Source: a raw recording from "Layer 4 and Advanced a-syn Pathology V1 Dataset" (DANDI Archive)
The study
Alpha-synuclein preformed fibrils, which seed Lewy-like aggregates, were injected into mouse primary visual cortex (V1), and neuronal calcium was imaged there in vivo: layer 4 at 3-6 months after injection, and another mouse line at 11-13 months.

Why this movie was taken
It is one of many runs collected to follow V1 activity after injection, not chosen for its content. Live Scnn1a-Cre:GCaMP8s mouse 1304, 6 months after injection, spontaneous run (spont01); no stimulus times are given. Whether this mouse received fibrils or was a control is not stated. Two-photon imaging of GCaMP8s, targeted mainly to layer 4 excitatory neurons; it brightens when they fire and does not label aggregates. Left: fluorescence, fixed contrast. Right: same field, dF/F against each pixel's 30th percentile in the clip, black 0% to white +91%; fine speckle is noise, embossed edges are tissue motion. Imaged at 10 Hz; raw frames 26-625 of 3000, 4 averaged per frame (0.4 s), 150 frames, 0-59.6 s, so faster events are blurred. Single plane, resized from 512 to 320 px, smoothed, rigidly aligned (shifts up to 2 px); bleaching not corrected. Scale not recorded; view may be rotated or mirrored.

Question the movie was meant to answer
What spontaneous calcium activity, if any, occurs in this field, where and when, and is it shared between cells?

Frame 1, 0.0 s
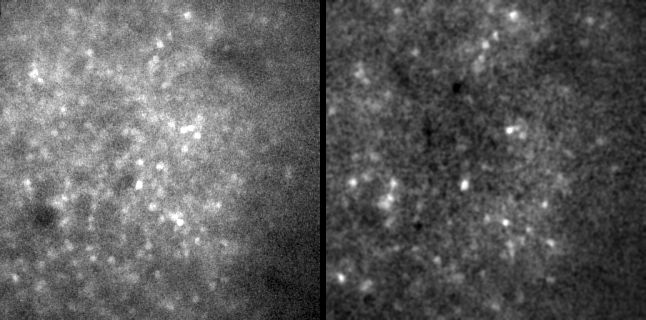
These are mostly layer 4 excitatory neurons of mouse primary visual cortex. In other work, these cells receive thalamic input that neighbouring cortical excitation amplifies (PMC5199194), and they pass activity to layers 2/3, while local inhibitory neurons restrain them. When such a cell fires, calcium enters through voltage-gated channels and binds GCaMP8s, which brightens and then dims as calcium is cleared. With no stimulus times given, the run probes ongoing activity: which cells fire, and whether they fire together. Fibrils could alter this by disturbing synapses or excitability, but this mouse's treatment is unstated and GCaMP cannot show aggregates.

The network is already sparsely active. A few compact, soma-sized spots, including an isolated cell near the centre and one in a small group above it, stand far above their own quiet level. The whole field sits about 30% above its clip baseline, nearly as much on the poorly expressing flank, so that general offset is not evidence of firing. Several adjacent spots on one flank are raised together, which may reflect shared input, though one frame cannot separate that from chance overlap or tissue motion. The diffuse glow between somata is probably neuropil plus out-of-focus cells. Round dark gaps are probably blood vessels, and the dim flank probably reflects weaker expression or optical shading, so its apparent quiet says little about firing.

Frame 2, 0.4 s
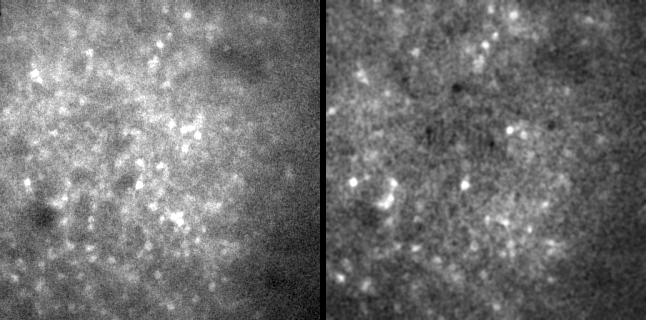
The layer 4 network shows no clear change in firing over this 0.4 s. The whole field brightens by about 9%, and the poorly expressing flank and the large dark gap, probably a vessel, rise by nearly the same fraction. Calcium entering dendrites and axons should differ between dense and sparse tissue, so a change in the light reaching or leaving the cortex explains this even rise better than network activity, although a shared neuropil signal is not excluded.

Against that common rise, the strong cells keep their place. The isolated cell near the gap, the central cell and the brightest cell of the group above all remain near the display ceiling, consistent with continued spiking or incomplete calcium clearance. The adjacent curved cluster gains no more than the field does, so its brightening is not evidence of extra spikes. One compact cell below centre loses ground against its surroundings, so the cells do not all change alike. One interval cannot show whether they share a common drive.

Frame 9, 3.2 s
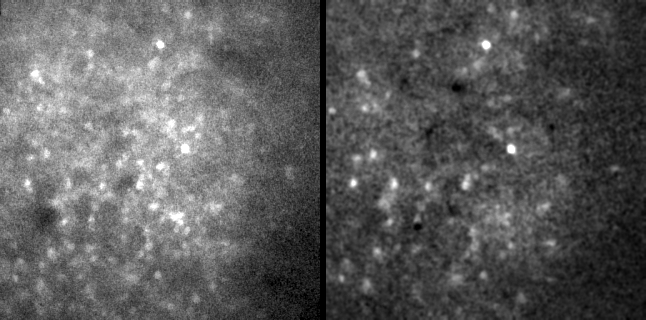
Two well-separated layer 4 neurons become the strongest while others fade, so activity changes cell by cell rather than across the whole network. The lower member of the group above centre climbs from about 1.2 s. A cell higher in the field, already strongly raised at 0.4 s, reaches the display ceiling by about 1.6 s. Both hold there from 2.4 to 3.2 s. Such a plateau probably reflects repeated spiking, as GCaMP8s signals from brief firing usually decay within a second.

Meanwhile, the group's previously brightest cell fades, and another upper cell peaks around 1.2-1.6 s and then declines. Opposite changes in close neighbours argue against focus drift and for cell-specific drive. The two strong cells overlap in time, but one overlap cannot establish shared input.

The diffuse signal dips, peaks at 1.6 s slightly above its 0.4 s level, then falls by about a tenth by 3.2 s while these two cells stay bright. The poorly expressing flank follows the same course, so the swing is weak evidence of neuropil activity. The curved cluster by the gap also weakens.

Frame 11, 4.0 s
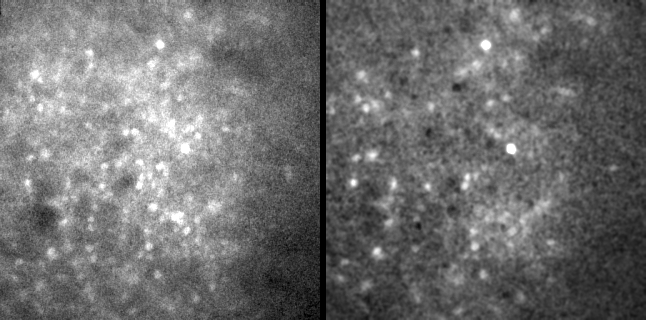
The two strongest layer 4 neurons stay active while a local patch of tissue begins to rise. Both cells remain at the display ceiling, a plateau now lasting at least 1.6 s, which strengthens the case for repeated spiking over slow decay after one burst, although the ceiling hides any change in firing rate.

The glow between somata climbs everywhere by roughly 5-12%, most on the poorly expressing flank. A network calcium rise should not favour that flank, so most of this general brightening is probably a change in light rather than activity. In a patch below and beside the centre the glow also gains slightly relative to the rest of the field, which may be local dendrites, axons and out-of-focus cells becoming active. Because the two cells were already strong while the glow was low, their firing does not simply follow it.

A few smaller cells rise moderately, including one in the upper field and one low in the field, while the curved cluster by the gap stays weak. Cell-specific firing is therefore clear, and shared drive is at most local.

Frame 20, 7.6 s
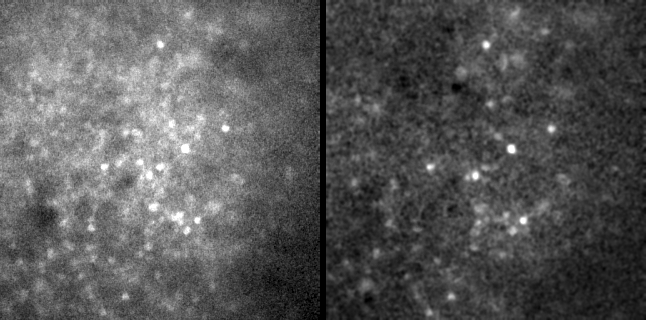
A local neighbourhood of layer 4 becomes active and several separated neurons join it, before the signal narrows to a few strong cells. The patch below centre stands about 9% above the rest of the field from 4.8 to 6.4 s, with several neighbouring somata raised inside it, and has roughly halved by 7.6 s. Because it is confined while the rest of the field does not share it, this is better evidence of local shared or recurrent input than the general glow, though out-of-focus light could link neighbours.

Between about 4.0 and 4.8 s at least four neurons begin to rise: one in the patch, one across the centre, one toward the poorly expressing flank beside the long-active pair, and one at the lower edge. A cell below centre climbs more gradually over the same period. Such close onsets in separated cells are a candidate for common drive, although chance overlap remains possible. They then diverge: the lower-edge cell peaks near 6 s and fades, while the other three keep building to 7.2-7.6 s.

The long-active pair stays at or near the ceiling. Over five seconds, repeated firing is more likely than slow clearance, although abnormal calcium handling cannot be excluded.

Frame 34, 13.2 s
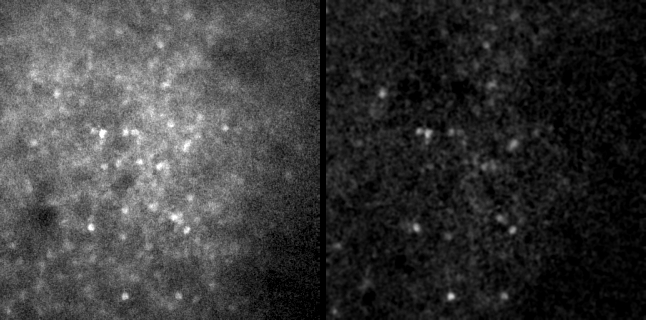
Layer 4 activity passes to different neurons in two waves. The long-active pair subsides, the upper cell from about 8.0 s and the lower from about 9.2 s. This recovery weakens the idea of permanently failed calcium clearance and fits repeated firing that slows or stops, perhaps through spike-frequency adaptation, inhibition or loss of drive. As they fade, a cell in the patch below centre reaches the ceiling around 9.6 s, just after its neighbour peaked. One low in the field and one across the centre become strong by 9.6 s and persist to 12.4 s, and a second cell at the lower edge joins them.

Then, within one 0.4 s step at 12.8 s, at least three widely separated neurons switch on: one just above centre, one in the upper field and one beside the formerly active lower pair cell. The neuron low in the field below the small central gap steps up with them. A common input could recruit them, but chance could also align this many onsets.

The field dims by about 13% from 12.4 to 13.2 s, even on the poorly expressing flank. The pattern of quiet somata is unchanged across the drop, so the dimming is probably a change in light rather than network silencing or a marked focus shift, and the new cells persist through it.

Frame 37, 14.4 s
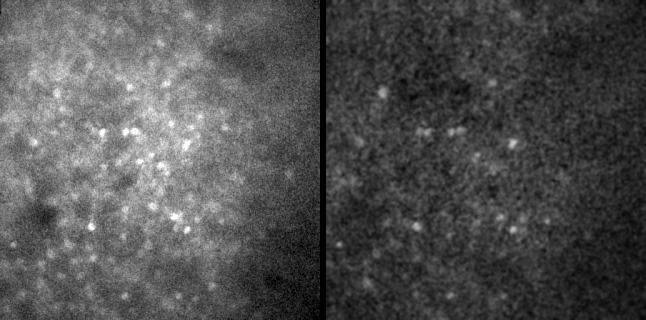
The neurons recruited at 12.8 s stay active as the field brightens again, so they were not a passing effect of the dimming. Baseline signal recovers by about a tenth, at least as much on the poorly expressing flank as elsewhere, which fits returning light better than a network calcium rise. Several separated cells, including one in the upper field, one low in the field and one across the centre, dip at 14.0 s and mostly recover by 14.4 s. Such a brief shared dip fits a small tissue displacement blurring compact somata better than paused firing.

Some changes are more local. Two cells at the lower edge fade progressively while the background rises, as expected if their firing slows and calcium clears. Near the centre, a diffuse patch strengthens at 13.6 s and then weakens, perhaps from local neuropil activity. It is too brief to be secure evidence of shared drive.

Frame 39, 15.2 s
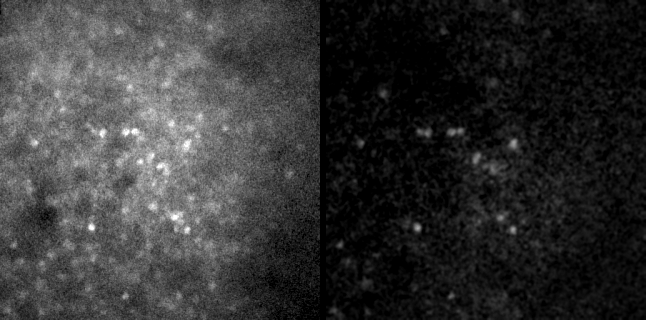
A handful of layer 4 neurons stay elevated while the whole field dims. The glow falls by about 14% in two steps, somewhat more in the upper field and around the large gap, but the poorly expressing flank loses nearly as much. The resting pattern of somata is preserved, so this is probably a change in light with little to say about network silencing, although a fall in shared neuropil activity could contribute.

Against that falling background, the cell just above the centre that flashed at 12.8 s strengthens again by 14.8 s and remains clear at 15.2 s. Probably it is firing, since a shared loss of signal would not brighten it. The adjacent pairs in the group above keep a raised signal, which fits continued spiking, while the upper-field cell fades slowly, as expected if its firing slows and calcium clears. These differing courses favour cell-specific activity over a common state change.

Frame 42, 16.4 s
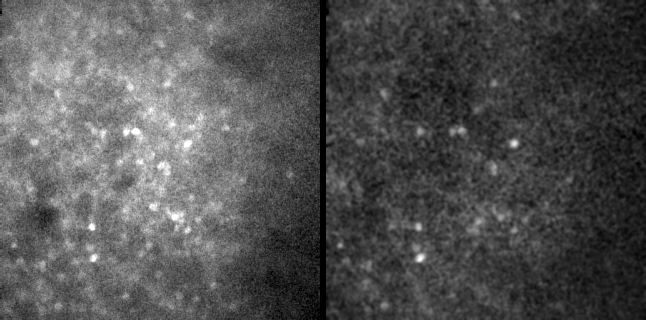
A layer 4 neuron low in the field becomes strongly active just as the diffuse signal recovers. It is barely raised at 16.0 s, yet is among the strongest cells at 16.4 s. That abrupt onset fits a burst of spikes opening calcium channels, since GCaMP8s rises quickly. Its jump far exceeds that of its neighbours and of the field, so a general light or focus change is a poor explanation, although a local shift into plane remains possible.

The glow between somata stays low at 15.6 s, then climbs in two steps, most in the lower field on the side of the large gap and least on the poorly expressing flank. Much of this is a general brightening like earlier ones, but the unevenness could include returning neuropil activity. The new cell's coincidence with it is therefore weak evidence of shared drive.

A cell on the far side of centre also strengthens at 16.4 s, while the one just above centre fades from 15.6 s, so its second rise was brief. The paired cells stay moderately raised. Activity is again turning over cell by cell.

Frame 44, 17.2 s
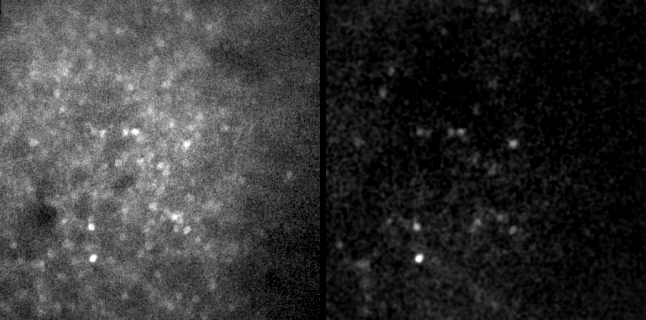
The recently activated low cell keeps its calcium high while the rest of the field dims. It reaches the display ceiling at 16.8 s and stays there at 17.2 s, although the signal around it falls by about a tenth. This weakens the idea that its onset was only a brief shift into plane. Continued spiking is the likelier cause, though slow clearance after a large burst could contribute over this short interval.

The neuron above it, the paired cells and the far-side cell look weaker by 17.2 s. The neuron above and the far-side cell do not weaken relative to the dimmed field, so their apparent decline is not evidence that they fired less.

The dimming takes nearly the same fraction from every region, the poorly expressing flank included, while the resting pattern of somata is kept. It is another in a series of field-wide dips, probably changes in light more than tissue movement, although a shared fall in neuropil activity may add to it. The selective persistence of one cell is better evidence of neuronal activity than the common dimming.

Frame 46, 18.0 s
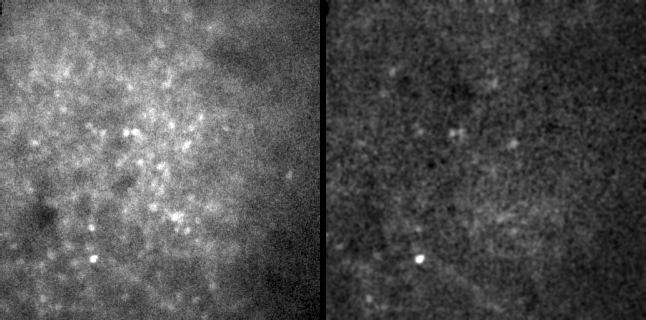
One layer 4 neuron keeps firing while its neighbour subsides, and diffuse signal returns around them. The low cell holds at or near the display ceiling through 18.0 s, more than a second after its onset. A plateau this long makes repeated spiking more likely than slow clearance of a single burst, although the ceiling hides rate changes. The neuron just above it fades as the background rises, as expected if its spiking slows and calcium clears. The far-side cell weakens too, so these cells do not share one time course with the low cell.

The glow between somata climbs by 14-20% in two steps, most on the poorly expressing flank, where neuropil calcium should contribute least. This again fits returning light rather than a network burst. The patch below and beside the centre, active at about 4-6 s, is only slightly above the rest of the field at 18.0 s. Renewed local neuropil activity is possible there, but it is weak evidence of shared drive.

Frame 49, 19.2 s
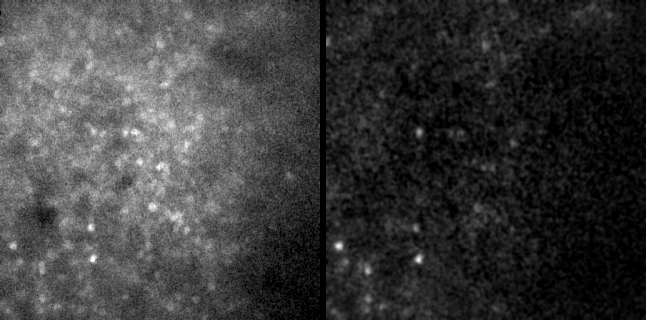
A new group of layer 4 neurons becomes active low in the field, beyond the large gap, as the long-firing low cell begins to subside. The group's brightest cell, only faint through 18.4 s, jumps by 18.8 s and stays strong at 19.2 s, a rapid onset that fits a burst of spikes. A neighbour rises more weakly in the same step, and the tissue between them gains about 9% relative to the rest of the field. A confined rise of somata and neuropil together suggests shared local input.

The diffuse signal elsewhere falls by about a tenth at 18.8 and 19.2 s, equally on the poorly expressing flank, so the general drop is probably a change in light. It cannot by itself explain a corner that stands out more, though out-of-focus light from the brightest cell could exaggerate the group's synchrony.

Beside the paired cells, one member strengthens from 18.4 to 18.8 s and persists, while its companions fade, again favouring cell-specific drive. The patch below centre loses its broad glow by 18.4 s, leaving a few weak somata that then dim, so its slight rise at 18.0 s was brief.

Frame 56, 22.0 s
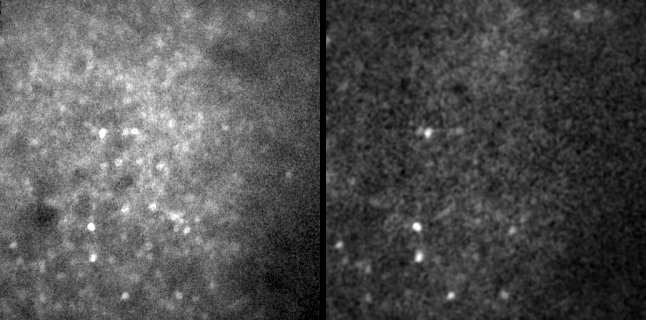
At least four separated layer 4 neurons become active almost together, a strong candidate for shared drive. Between 20.0 and 20.8 s, two cells at the lower edge emerge, the neuron above the long-firing low cell climbs again, and a member of the paired group lights up beside the one that strengthened at 18.8 s. The low cell, which had been fading, also rebrightens at 20.4 s, as if a second burst followed its first. Three of these, the pair member and the two lower-edge cells, were also active together around 10-13 s before falling silent by about 20.0 s, so the same cells appear to be recruited again. The glow between them stays low through 21.2 s, so a small subset was probably engaged, by common input or recurrent excitation. Chance overlap remains possible, and 0.4 s steps cannot show which cell led.

These cells then diverge: one at the lower edge weakens by 22.0 s, while the other four stay strong. The corner group declines gradually, as expected if firing slows and calcium clears. At 22.0 s the whole field brightens by 9-17%, even on the poorly expressing flank, so a change in light probably inflates the final brightening.

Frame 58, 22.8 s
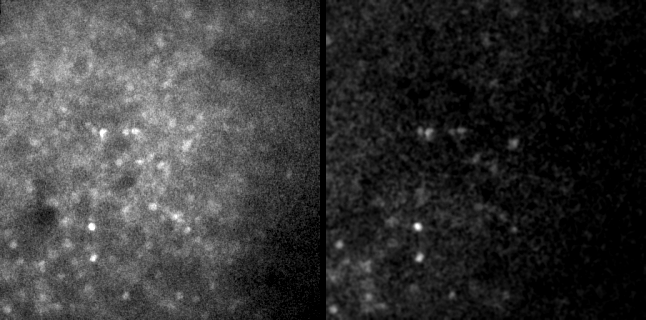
The cells recruited together around 20.8 s now take different courses. The neuron above the long-firing low cell stays at the display ceiling, probably still spiking, and the low cell and the bright neuron beside the paired cells hold their signal relative to the dimming field, so they too have probably not stopped. The strongest lower-edge cell falls to about half its signal by 22.8 s and the other is nearly gone, as expected if their firing slows and calcium clears. Whatever drove the group did not keep it locked together.

A neuron on the far side of these cells, active earlier around 13-18 s, switches on again at 22.4 s and persists at 22.8 s against a falling background, so it has probably resumed firing.

The field dims in two steps, by about 17% on the poorly expressing flank but only 8% in the corner beyond the large gap. There one small cell switches on at 22.8 s and the tissue stands about 12% above the rest of the field. This repeats the local rise of 19.2 s in the same place and fits renewed local neuropil and somatic activity riding on a general change in light, although the gradient leaves its size uncertain.

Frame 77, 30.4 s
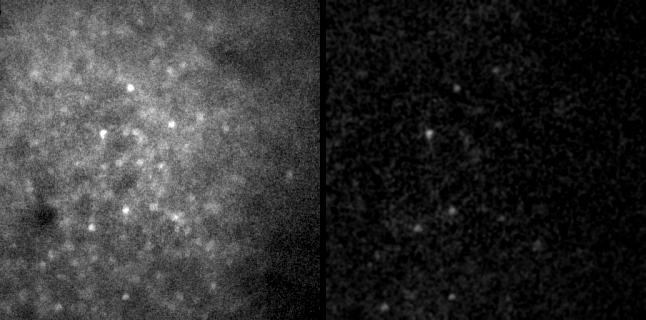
Layer 4 firing continues in a changing set of several neurons, and falling field brightness makes it look quieter than it is. The neuron above the long-firing low cell leaves the display ceiling by 23.6 s but stays active and partly rebrightens by 28.0-28.4 s. The low cell and corner group largely fade, probably as firing slows and calcium clears. At 24.4 s two separated neurons switch on in the same 0.4 s step: one near the large gap, which fades within about two seconds, and one below and beside centre, which lasts several seconds. Another neuron below centre appears abruptly at 26.4 s and stays raised.

One member of the paired cells remains high throughout while its companions fade, again pointing to cell-specific drive. An upper-field cell brightens in stages and is clearly active by 30.0-30.4 s.

The field dips at 23.6, 26.8 and 28.8 s, including the poorly expressing flank, while the resting pattern of somata is kept. These are probably changes in light and exaggerate every cell's apparent decline. Measured against their surroundings, the neurons are about as active as in the preceding seconds, so weaker network firing is not established.

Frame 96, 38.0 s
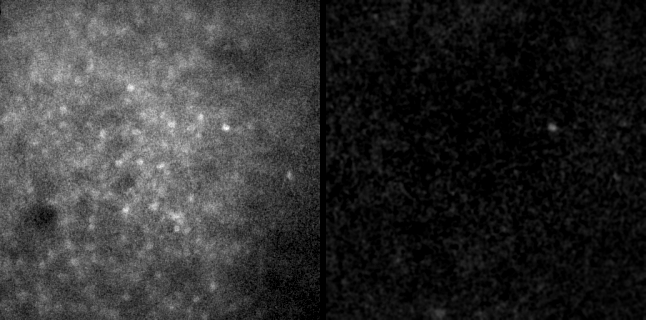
Layer 4 activity passes through a busy few seconds and then narrows sharply. The member of the paired cells active since 20.8 s stays high until about 35.6 s, the longest plateau so far, then drops to near its quiet level by 38.0 s. Some fifteen seconds of elevation suggest repeated spiking, and the full recovery argues against failed calcium clearance. The upper-field cell holds until about 35.6 s and then declines, though it is still brighter than its surroundings at 38.0 s.

Others follow different courses. A neuron near the centre bursts at 32.4-32.8 s and has mostly faded by 34.4 s. One on the far side of centre, toward the poorly expressing flank, switches on at 33.6-34.0 s and is still raised at 38.0 s. The cell below centre peaks at 34.8 s and then declines. The onsets are staggered, but several cells fall together from about 35.6 s, which could reflect a shared loss of drive.

The field dips at 32.8, 35.2 and 37.2 s, even on the poorly expressing flank, and partly recovers by 38.0 s. The cells fall relative to that background, so a general loss of light cannot explain the narrowing.

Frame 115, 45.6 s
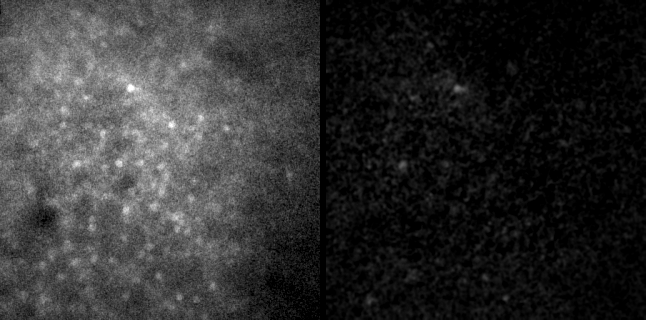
The layer 4 field passes through its quietest phase so far, then a few neurons become active again. The far-side cell is fading by 39.2 s and back to its quiet level by about 40 s, as expected if spiking stops and calcium clears. The upper-field cell also declines further. The lull is not complete: a neuron just beside that cell switches on abruptly at 38.8 s, fitting a burst, and fades over about two seconds. The scarcity persists when cells are judged against their dimming surroundings, so a shared drop in drive is plausible and lower light alone is not enough.

Activity then returns cell by cell. An isolated cell on the poorly expressing flank rises modestly near 41.2-41.6 s. The upper-field cell climbs again from 41.6 to 42.4 s and, apart from a brief dip at 44.8 s, stays strong to 45.6 s. A neuron to one side brightens with it and fades sooner, and a cell beside the centre emerges at 45.6 s. The ratio view understates the upper cell, because its baseline includes long active periods, so its modest look does not mean fewer spikes.

The tissue around the upper neurons stands up to about 10% above the rest of the field at 42.4-43.2 s, which probably reflects local neuropil or out-of-focus neurons sharing input.

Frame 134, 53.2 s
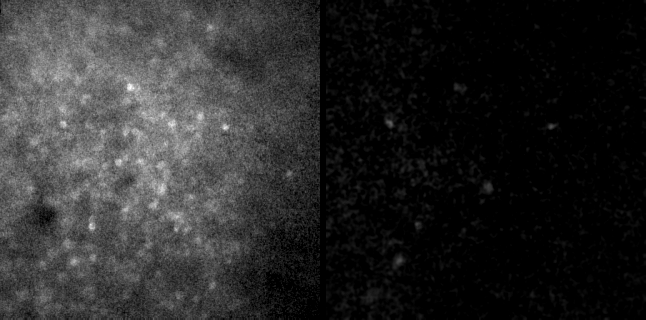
Two familiar layer 4 neurons switch on together again. At 49.6 s the neuron that fired so long low in the field and the one just above it, both quiet at 49.2 s, rise in the same 0.4 s step. They stay raised at 50.0-50.8 s although the whole field dims, the poorly expressing flank included, so spiking is likely and a focus shift is not needed. These two also brightened together at 20.4 s, so their repeated pairing suggests common input or recurrent coupling, though two events could still be chance.

They then diverge: by 52.0 s the lower has faded much more than its partner, while the far-side cell toward the poorly expressing flank, last active around 34-38 s, becomes strong again. By 53.2 s all three have weakened, as expected if firing slows and calcium clears, and several scattered cells rise modestly, one below centre most clearly at 52.8 s.

The upper-field cell stays bright through 50.4 s and then dips, while a neighbour in the upper field is active from about 45.6 to 48.4 s. The cell beside the centre had largely faded by 48.0 s. The upper field's glow remains slightly above the lower field's at 48.0 s, perhaps from local neuropil.

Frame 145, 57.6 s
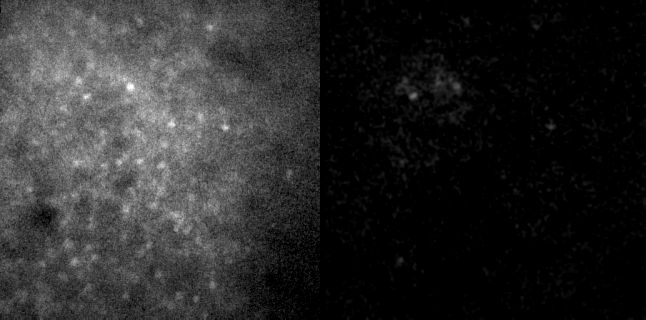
Layer 4 activity stays sparse, with one neuron firing again and a small upper-field neighbourhood clearly active. The cell toward the poorly expressing flank, weak at 53.2-54.0 s, is strong by 54.8 s and holds to about 55.6 s before fading over roughly two seconds. It outlasts changes in the surrounding glow, so a second burst followed by calcium clearance is likely. The upper-field cell rises to its strongest signal of the clip at about 55.2-55.6 s, although the ratio view mutes it because its baseline includes long active periods. One neuron beside the small central gap is raised from 54.4 to 56.4 s, and another near the upper edge appears at 54.4 s, while the neurons raised lower in the field at 53.2 s largely fade.

A confined patch beside the upper-field cell stands about 7-12% above the rest of the field from 54.0 to 57.6 s, dipping near 56.8 s, and at 57.6 s a newly bright neuron lies inside it. The patch occupies the same place as the one seen at about 42-43 s. This recurrence probably reflects local neuropil or out-of-focus neurons sharing input and makes a passing focus tilt less likely, though a local axial shift remains possible.

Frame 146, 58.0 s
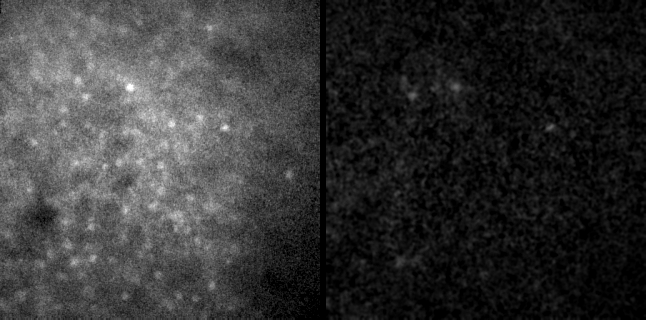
The layer 4 field brightens evenly over this 0.4 s, and a change in light explains it better than a network burst. The rise is about 6-11% everywhere and as large on the poorly expressing flank, where a neuropil calcium increase should show least. The cell toward that flank looks stretched and gains little beyond the common rise, so there is no good evidence of renewed spiking.

In the upper-field neighbourhood, the diffuse patch stands less far above its surroundings, while the neuron that brightened inside it at 57.6 s dims and the neighbouring upper-field cell stays raised. The first neuron's decline against a rising background fits calcium clearance after a short burst, though it could also have shifted slightly out of focus. The patch's weakening fits a local input that had come and gone over several seconds. Low in the field, one cell remains weakly raised, with no clear burst.

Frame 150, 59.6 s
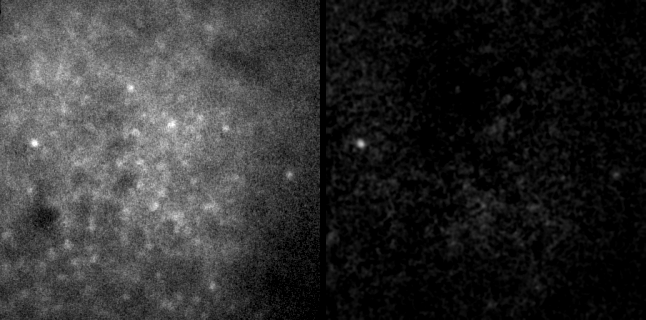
A single layer 4 neuron, well above the large gap, fires abruptly while the field changes little. It is dim but already visible at 58.0 s and shows no clear rise at 58.8 s, then becomes the strongest cell by 59.2 s and holds at 59.6 s. That onset within 0.4 s fits a burst of spikes. Its neighbours show no matching jump, so this looks cell-specific, though a local focus shift is not excluded.

The upper-field cell weakens slightly from 58.4 s, and the weakly raised cells low in the field are lost by 58.8 s. Some of that probably reflects spiking that slows as calcium clears, but the whole field dims by about 4-9% between 58.0 and 58.8 s, including the poorly expressing flank, which exaggerates both declines. An isolated cell on that flank is weakly raised toward the end. By 59.6 s faint diffuse signal returns below centre, too weak to establish neuropil activity.

The clip thus ends as it mostly ran: sparse firing led by individual cells, with a few small groups that switched on together and, in some cases, did so more than once.

